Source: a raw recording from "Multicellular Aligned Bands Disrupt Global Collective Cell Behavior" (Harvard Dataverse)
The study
The authors confine primary pig aortic valve interstitial cells (cell type inferred from the paper) to microcontact-printed circular collagen islands, nominally 400 µm across, on polyacrylamide gels of about 20 kPa, and study how the cells behave as a group. Separate experiments in the collection are time-lapses and islands depleted of calcium with EDTA.

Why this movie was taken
It is one of many untreated islands revisited daily. Grey is 10x phase contrast, about 1 µm per pixel (inferred); no fluorescent marker is shown. Four frames: culture day 1 (0 h, about 24 h after seeding), day 2 (27.5 h), day 3 (50.8 h) and day 4 (80.1 h). Standard medium with 10% serum, changed every 48 h; a caspase dye, not shown, was added before imaging. Single cells cannot be followed between frames. Focus, contrast and position vary between visits; black margins lie outside the camera field. Each frame was divided by its smoothed background, then given one fixed contrast.

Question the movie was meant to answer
How do the cover, shape and arrangement of the cells on a confined circular island compare from day to day?

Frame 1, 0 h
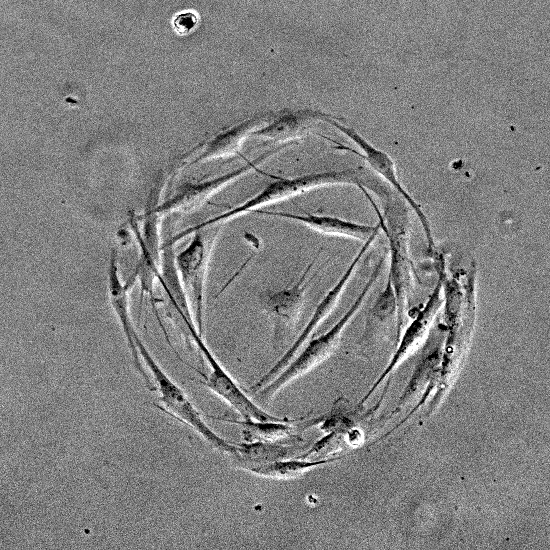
Valve interstitial cells are the fibroblast-like cells that maintain aortic leaflet matrix. In other work, stiff substrates push them toward a contractile, myofibroblast-like state. Here their integrins can grip only the printed collagen, so actomyosin pulls against a roughly 20 kPa gel inside a circular boundary, and neighbours can also pull on one another through calcium-dependent cadherin junctions. The daily visits ask how cover, cell shape and arrangement develop as the group shares this confined space.

About a day after seeding, the cells have attached, spread and polarised, but they do not yet form a continuous layer. Most are long spindles with tapering processes, crowded and partly overlapping along the rim, where their bodies bend with the boundary. The gel outside carries no spread cells, so the adhesive edge is holding. Further in, several spindles cut across the circle as straight chords, as expected of cells under tension between end adhesions, though force is not measured here. The centre is mostly open, with one faint, flattened patch that is probably a thinly spread cell. A rounded, refractile cell at the rim could be dividing, dying or poorly attached; one frame cannot distinguish these.

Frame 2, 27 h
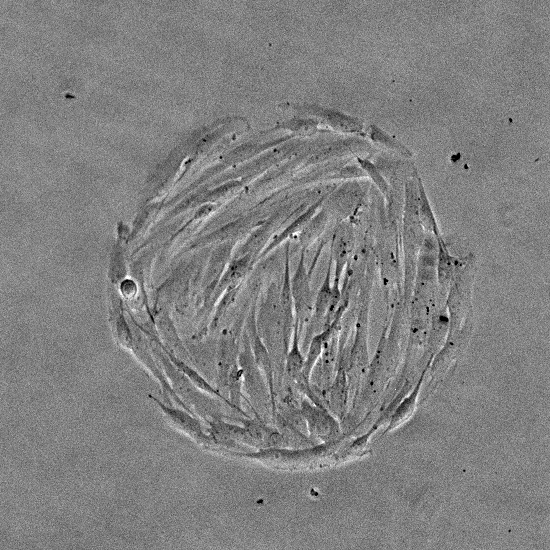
The valve cells have closed the open centre and become a nearly continuous sheet, with only narrow, slit-like possible gaps between some central cells. Division in 10% serum, inward migration from the crowded rim and further spreading could each contribute; the 27 h gap hides their shares. Many bodies now look broader and fainter than the earlier dark spindles, which suggests flatter cells, although focus and contrast also differ between visits.

The cells have also gained local order. Neighbours lie side by side in streams: one sweeps obliquely across the upper-left part of the island, and another runs more steeply through the centre and right, while rim cells still bend along the boundary. Crowded elongated cells commonly align by steric contact and contact guidance; cadherin junctions and shared tension may help, but neither is visible here. The collagen edge still confines the group, but at the lower right the main cell border now lies roughly 25 µm inside the earlier rim, with only a thin fringe beyond it; rim cells there have probably drawn in or shifted inward. A rounded cell at the left rim could be dividing or detaching.

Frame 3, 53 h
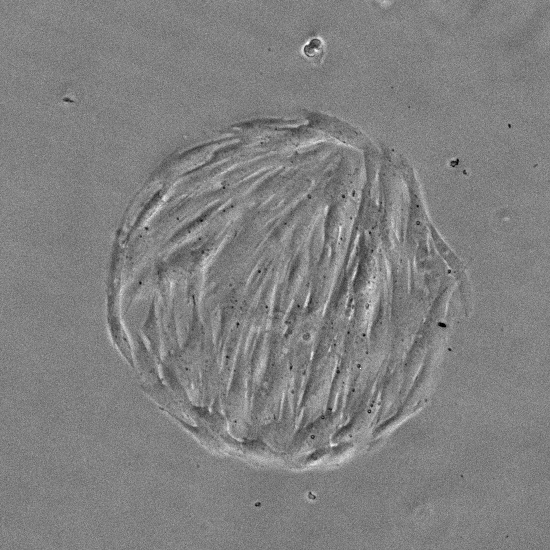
The valve cells have gone from two loosely separate streams to a more coherent, closely packed sheet. The central slits have largely closed, and long, nearly parallel cells now run steeply through the middle and toward the bottom. The upper-left stream keeps its oblique course, so together the streams form a fan converging near the upper-right rim. At the lower rim, the central cells meet boundary-following cells at a steep angle, so the edge orients its neighbours but does not turn the whole group circular.

Continued division in serum probably adds crowding, making cells align as they slide and turn against one another. Contractile tension could stabilise this order, but neither cell number nor force is measured. At the lower right, the main cell border has stayed about where it was at 27 h, still inside the original rim, while the thin fringe beyond it has mostly gone. This could be continued withdrawal or local loss of spreading, though focus differs. The rounded cell at the left rim is gone; it may have divided, respread or detached. The refractile body off the island cannot be traced to it.

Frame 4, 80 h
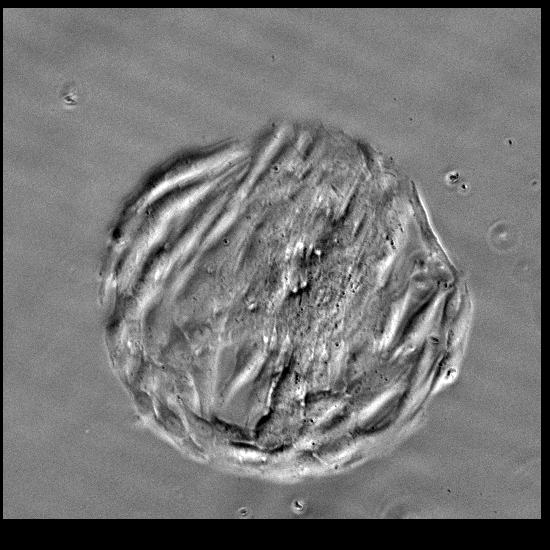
The valve cells remain a confined, nearly continuous sheet, but they have reorganised from the fan into broader domains with a more shared oblique direction. The upper-left stream persists as thick bundles, the lower-right cells run roughly parallel to it, and the central cells have swung about 10° toward the same axis and lost their sharp outlines, leaving a granular region with finer oblique striations. The upper rim has changed most: cells that lay along the edge at 53 h have given way to bundles meeting it at a steep angle. The shared axis now overrides the edge there. Crowding and contractile pulling probably turned neighbouring cells together; in confined rat fibroblasts, a turn from edge-following to end-on needs contractility and cell–cell adhesion (PMC8478414). The 29 h gap hides the route here.

Strong relief and abrupt, step-like borders near the lower centre suggest local thickening, overlapping layers or a fold; different focus and contrast exaggerate this. Central granularity could reflect overlapping cells, deposited matrix or stressed cells, so it does not establish death.

Cells again occupy the lower-right margin, so the earlier drawing-in was not lasting. Just above, a straight, bright-edged border suggests a taut cell edge spanning adhesions. The refractile cell or fragment at the lower-right rim has an unknown fate.

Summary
Valve interstitial cells grip the printed collagen through integrins and pull on the gel and one another with actomyosin. Because the collagen ends at a circle, crowding, contact guidance and tension act within a fixed boundary. At 0 h (day 1), separate spindles crowded the rim and crossed the interior as straight chords, leaving the centre mostly open. By 27 h, the cells had formed a nearly continuous sheet with local streams, through an unknown mix of division, migration and spreading. By 53 h, the streams had packed more tightly into a fan of nearly parallel cells, while most rim cells still followed the boundary. By 80 h, the sheet had reorganised into broader, more nearly shared oblique domains, with thick bundles on one flank, a granular centre and step-like borders near the lower rim; at the upper rim, bundles now met the edge steeply instead of following it. The island stayed confined throughout. Its strong relief at 80 h suggests thickening or layering, although focus and contrast exaggerate this. Force, cell number and death were not measured.

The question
The movie answers this partly. Cover rises sharply between 0 and 27 h, when the open centre closes, and then stays nearly complete; the lower-right margin is drawn in at 27 and 53 h and covered again at 80 h. The outline remains roughly circular, about 365–380 µm across, with one flattened arc in all four frames. This island keeps its rim, whereas two of three sister islands opened examined for comparison pull away from part of theirs by the last visit. Cell shape goes from separate spindles to flatter-looking, tightly packed bodies at 27 h, then long parallel cells at 53 h, with no clear narrowing; individual outlines are hard to read in the centre at 80 h. Arrangement progresses from rim cells and chords to streams, a fan and oblique domains. The interior is already almost uniformly aligned at 53 h; the last step mainly rotates the centre and upper rim toward the flanks. Daily gaps, changing focus and the lack of cell tracking leave the mechanisms open, and one island cannot show what is typical.

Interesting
First, oblique cells occupy the same flank at every visit, but that direction is also the local direction of the edge, so the boundary alone could maintain it. The centre does not simply keep its first direction: it lies about 50° from horizontal at 0 h (set by a few chords), 70–79° at 27 h, about 70° at 53 h and 60° at 80 h. This weakens the idea that early cells template later alignment; the late swing may instead spread inward from edge-aligned flanks, which is a guess. Tracking labelled cells hourly across many islands would test it.

Second, the right-hand rim has a flattened arc ending at a step at every visit, including 0 h, when only separate spindles lined it; it is straight or slightly concave from 27 h. Its presence from the start favours missing or weak collagen there, with cells later forming a taut bridge, over tension alone. I am fairly sure the feature recurs, but unsure of its cause. Fluorescent collagen, actin staining, traction microscopy and laser cutting would separate a printing defect from tension.

Third, step-like borders appear near the lower centre at 80 h, where central cells met rim-following cells at 53 h. A sister island also shows a granular centre bounded by steps at 80 h, so focus in this frame is unlikely to be the whole explanation. Misaligned groups may overlap, fold or partly retract there; in myoblast sheets, cells climb over one another at stationary orientation defects, helped by secreted matrix (PMC10019763). Confidence is low. Confocal sections with nuclear, actin and matrix labels would distinguish these.

